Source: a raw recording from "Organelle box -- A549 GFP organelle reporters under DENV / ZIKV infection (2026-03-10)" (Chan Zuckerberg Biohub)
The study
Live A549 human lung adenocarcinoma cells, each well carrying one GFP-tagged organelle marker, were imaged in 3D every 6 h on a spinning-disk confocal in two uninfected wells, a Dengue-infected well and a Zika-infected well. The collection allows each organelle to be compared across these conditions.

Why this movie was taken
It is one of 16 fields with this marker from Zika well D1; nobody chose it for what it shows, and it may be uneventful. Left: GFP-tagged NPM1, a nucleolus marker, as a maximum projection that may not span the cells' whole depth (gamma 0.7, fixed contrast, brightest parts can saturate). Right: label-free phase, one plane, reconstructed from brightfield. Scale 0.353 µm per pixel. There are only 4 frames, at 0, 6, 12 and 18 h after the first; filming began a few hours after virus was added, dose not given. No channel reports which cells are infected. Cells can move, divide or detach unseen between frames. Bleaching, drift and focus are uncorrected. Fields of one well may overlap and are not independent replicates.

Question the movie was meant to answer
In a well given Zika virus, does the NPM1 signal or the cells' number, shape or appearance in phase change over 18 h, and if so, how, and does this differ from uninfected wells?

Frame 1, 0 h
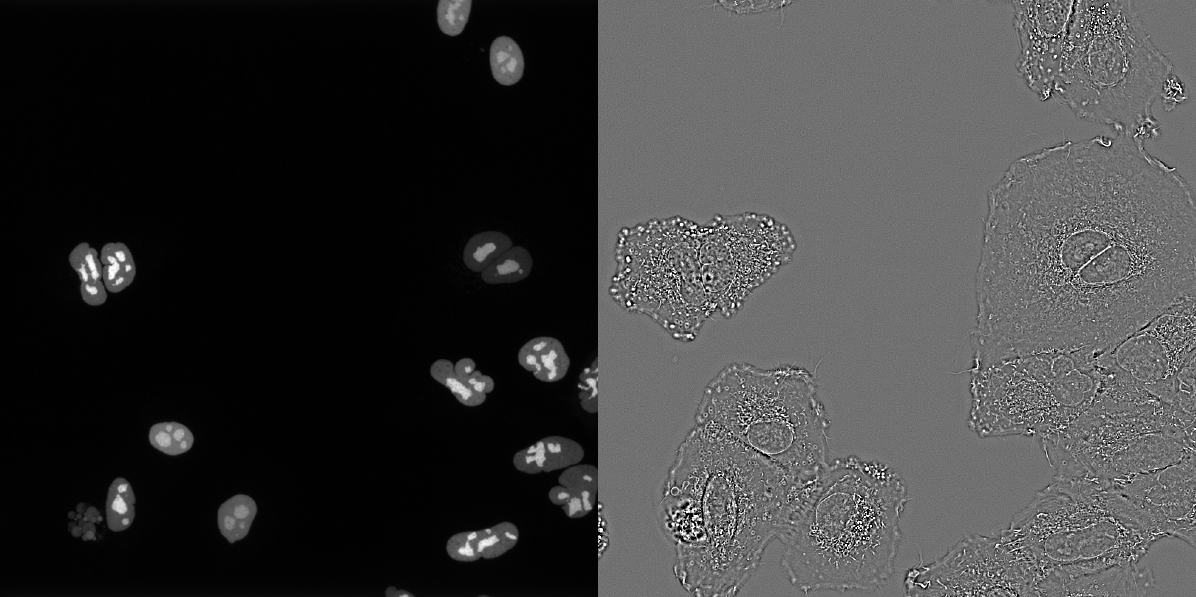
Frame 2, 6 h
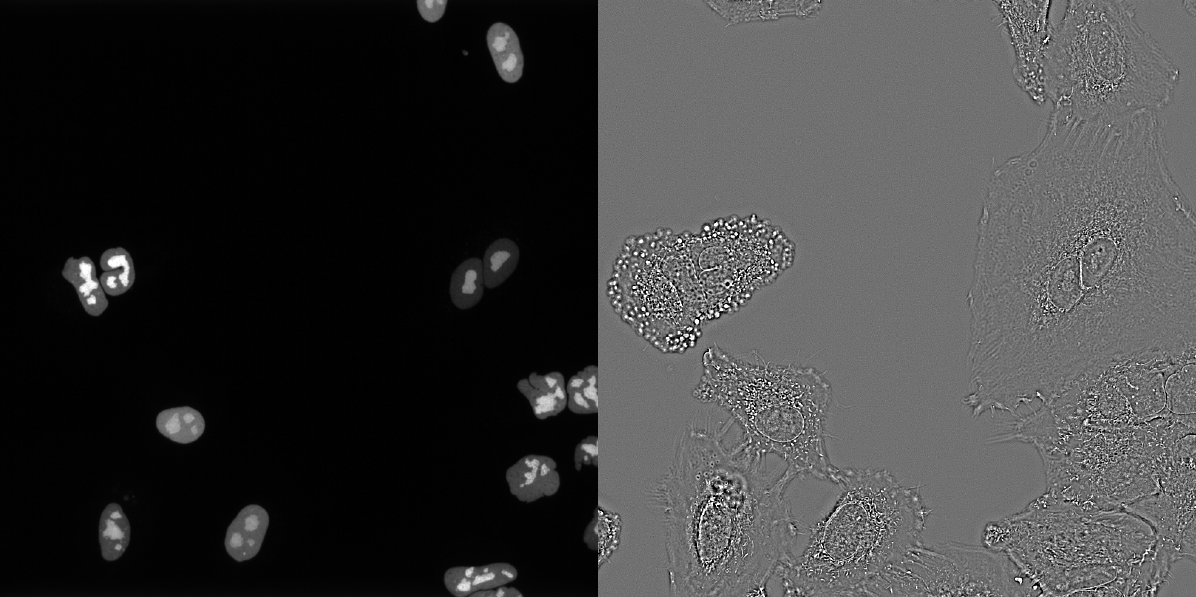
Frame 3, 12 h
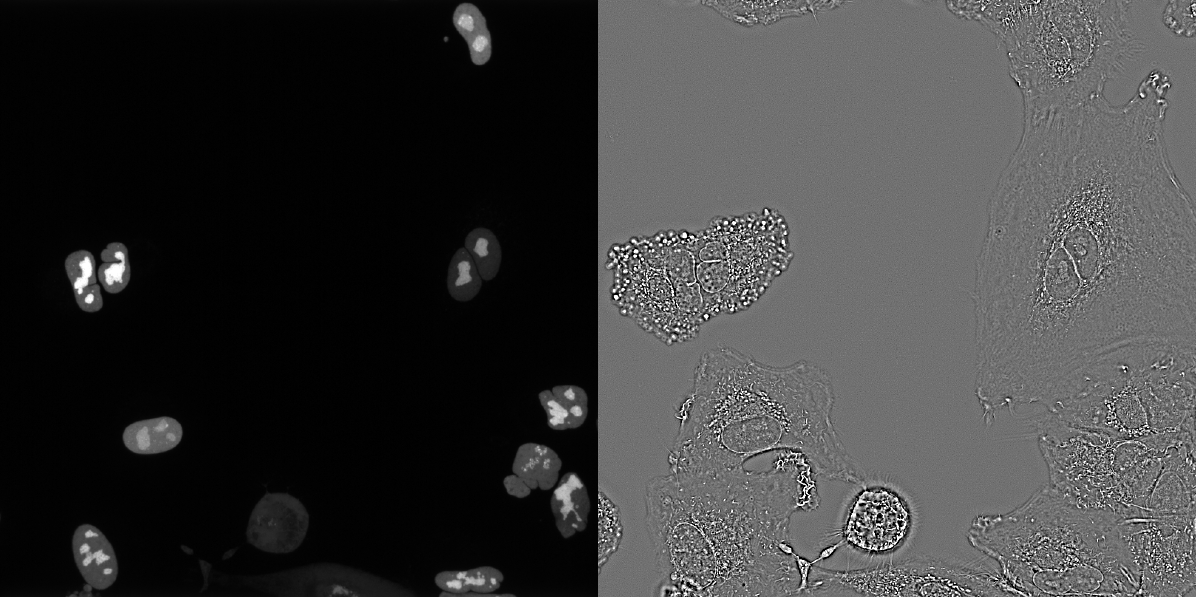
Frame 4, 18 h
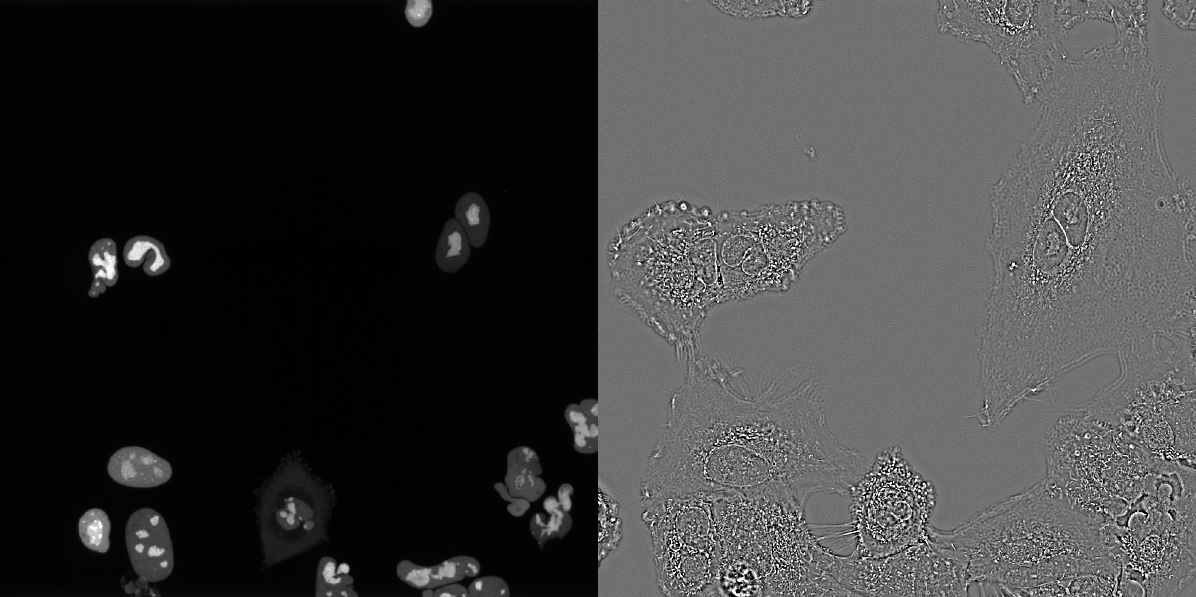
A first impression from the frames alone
One interphase nucleus breaks its nucleoli into clustered NPM1 specks and does not recover. At 6 h this nucleus holds an irregular NPM1-rich nucleolus. At 12 h it holds groups of small dim specks, and at 18 h these are dimmer still (nucleolar NPM1 about 3, then 2.2, then 1.9 times the nucleoplasm in the earlier notes). The specks stay grouped in a few territories instead of scattering, and no NPM1 appears in the cytoplasm, so the granular component seems to unravel in place inside a closed nucleus. In other work, blocking rRNA synthesis by RNA polymerase I gives rounded, compact nucleoli, whereas inhibiting CDK9 or RNA polymerase II transcription gives unravelled, necklace-like nucleoli. The pattern here resembles the second more (inference). Candidate causes are viral capsid or host shut-off, DNA damage, or late mitotic exit. Four uninfected fields had no match except cells leaving mitosis with cytoplasmic NPM1. It is one cell, tracked across 6 h gaps.

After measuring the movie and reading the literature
Nucleoli break into clustered specks in Zika-given well
In three fields of one well given Zika virus, a few cells that were not dividing had solid nucleoli early but clusters of small NPM1 specks inside an intact nucleus 12 to 18 h into filming, a change not found in four fields taken as uninfected; whether those cells were infected was not tested.

A nucleolus is the dense body where ribosomes are made; NPM1 marks its outer part. The first reader saw one Zika-well nucleus whose nucleolus became clustered specks. No stain shows which cells are infected, and there is one well per virus, so the cause below is inference.

The observation stands. At 0 and 6 h the nucleus has branched solid nucleoli; at 12 and 18 h, groups of specks. NPM1 contrast goes 5.2, 4.0, 3.2, 2.5, texture doubles, cytoplasm stays at background. The nuclear edge stays sharp and neighbours keep smooth nucleoli. The further dimming at 18 h is not specific: a compact neighbour falls as much.

It is not one cell. I counted 7 such nuclei, about 6 lineages, in three of three Zika fields, and one scored in the Dengue field. In shuffled late crops, partly blind, 12 of 83 Zika nucleus-frames, 1 of 27 Dengue and 0 of 110 uninfected were specked without cytoplasmic NPM1. At 0 and 6 h none of 172 was, apart from a dead cell. An automatic texture score agrees: late 11/78 Zika, 2/106 uninfected. Nuclei of one well are not independent; by field it is 3/3 against 0/4, p=0.029. Dengue alone is not significant (p=0.20). Two uninfected folders were identified only by list order.

Late mitotic exit looks similar and occurs in both conditions, but with cytoplasmic NPM1 and scattered specks. A ZIKV_6 pair had compact nucleoli at 6 h, before specks at 12 and 18 h. Low contrast does not create the texture: 0 of 19 equally dim uninfected nuclei score high, 10 of 36 in Zika do. The maximum projection could distort shapes; only the z-stack can settle that.

Mechanism is weaker than first proposed. Live NPM1-GFP under CDK9 inhibition makes non-merging globules and a brighter nucleoplasm (PMC10723795). The ZIKV_6 pair fits. The target's nucleoplasm does not rise between 6 and 12 h, and two singles go the other way: nucleoplasm falls and nucleolar contrast rises. So breaking up is common to all five tracked nuclei, while loss of nucleolar NPM1 is seen in three. I give a CDK9-like block about 25%.

Zika is already known to lower nucleolar NPM1 in neural cells (PMC5709411). What is left as new is the live sequence and clustered form in A549 cells. The deciding test is viral antigen, UBF and new RNA in specked cells, scored blind in replicate wells.

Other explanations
1. Late mitotic exit, about 5%. Such nuclei do show specks, in Zika and uninfected wells, but with cytoplasmic NPM1 (ring 6 to 15 vs 0.45) and scattered over the nucleus. The target is in interphase at all frames; the ZIKV_6 pair already had compact nucleoli at 6 h.
2. Imaging or measurement artefact, about 5%. Projection: the maximum projection may miss part of the depth, so a tilted or moved nucleolus could look thinner, and z overlap could fuse or split pieces. This cannot be tested without the z-stack. It should not make sharp specks in several nuclei late only in virus wells while neighbours stay smooth. Noise: the texture index is divided by contrast, so dim nucleoli could score high; but among low-contrast nuclei (ratio 1.3 to 2.4) 0/19 uninfected and 10/36 Zika exceed 0.24. Saturation affects some ZIKV_6 pair values (9 to 12% of pixels), so their starting excess is a lower bound. No averaging or splicing seen; 6 h gaps hide intermediates.
3. Stress or early death unrelated to virus, about 12%. For: target becomes lobed; a dead specked cell exists in ZIKV_8. Against: 0/110 uninfected; two affected nuclei are round and smooth.
4. Well effect unrelated to virus, about 13%. Cannot be excluded.
5. Pol I block: disfavoured, as CX-5461 concentrates NPM1-GFP in remnants; the brighter nucleoli-derived specks of the two singles leave it open in them.
6. Capsid, DNA damage, or transcription loss as upstream cause: not distinguishable. Alpha-amanitin did not reproduce the CDK9-inhibitor pattern.

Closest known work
Nearest: PMC5709411 (passages opened). Zika infection of rat and human neural progenitors and rat neurons disrupts nucleoli; in E-positive rat progenitors nucleolar NPM1 falls about 40%, territory shrinks, number of nucleoli does not change; 11% with MR766 lack nucleolar NPM1. Same: Zika, non-mitotic cells, NPM1. Differs: fixed neural cells; passages read describe no clustered specks; capsid alone had limited effect in proliferating cells.
PMC10723795 (passages opened): CDK9 inhibitors break NPM1-GFP into small non-merging globules with more diffuse signal; Pol I inhibitor concentrates it. Same: shape. Differs: drug, no virus; the diffuse rise is seen here in only two of five tracked nuclei.
PMC12548426 (passages opened): Oropouche virus moves NPM1 from nucleoli and suppresses Pol II. Different virus family and effector.
PMC8641875 (abstract only): nuclear Dengue NS5 antagonises PAF1C.
PMC5165206 (abstract only): Schmallenberg NSs disorganises nucleoli.
PMC6953166 (searched by words): Zika NS5 nuclear shells; no match for nucleolus.
Left as new: the live solid-to-specked sequence within single A549 cells, and the clustered-speck form.

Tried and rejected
Counting connected pieces and the opening-based fraction failed on clear positives, so were dropped. The texture index misses two of the 13 visually scored nucleus-frames (0.107 and 0.176) by a wide margin and flags dead, folded and mitotic-exit nuclei, including two in uninfected1_12 at 18 h (0.24, 0.25; cytoplasm 1.5 and 2.5); support only. Three partial cases (two in ZIKV_7, one in ZIKV_8) were not counted. Phase gave no clear infection sign in affected cells. Overlap between Zika fields: peak correlation 0.13 to 0.23, versus 0.27 for one field against itself 18 h later, so uninformative; partial overlap is not excluded. Viewing the two older uninfected folders was refused; they were scored from disk.

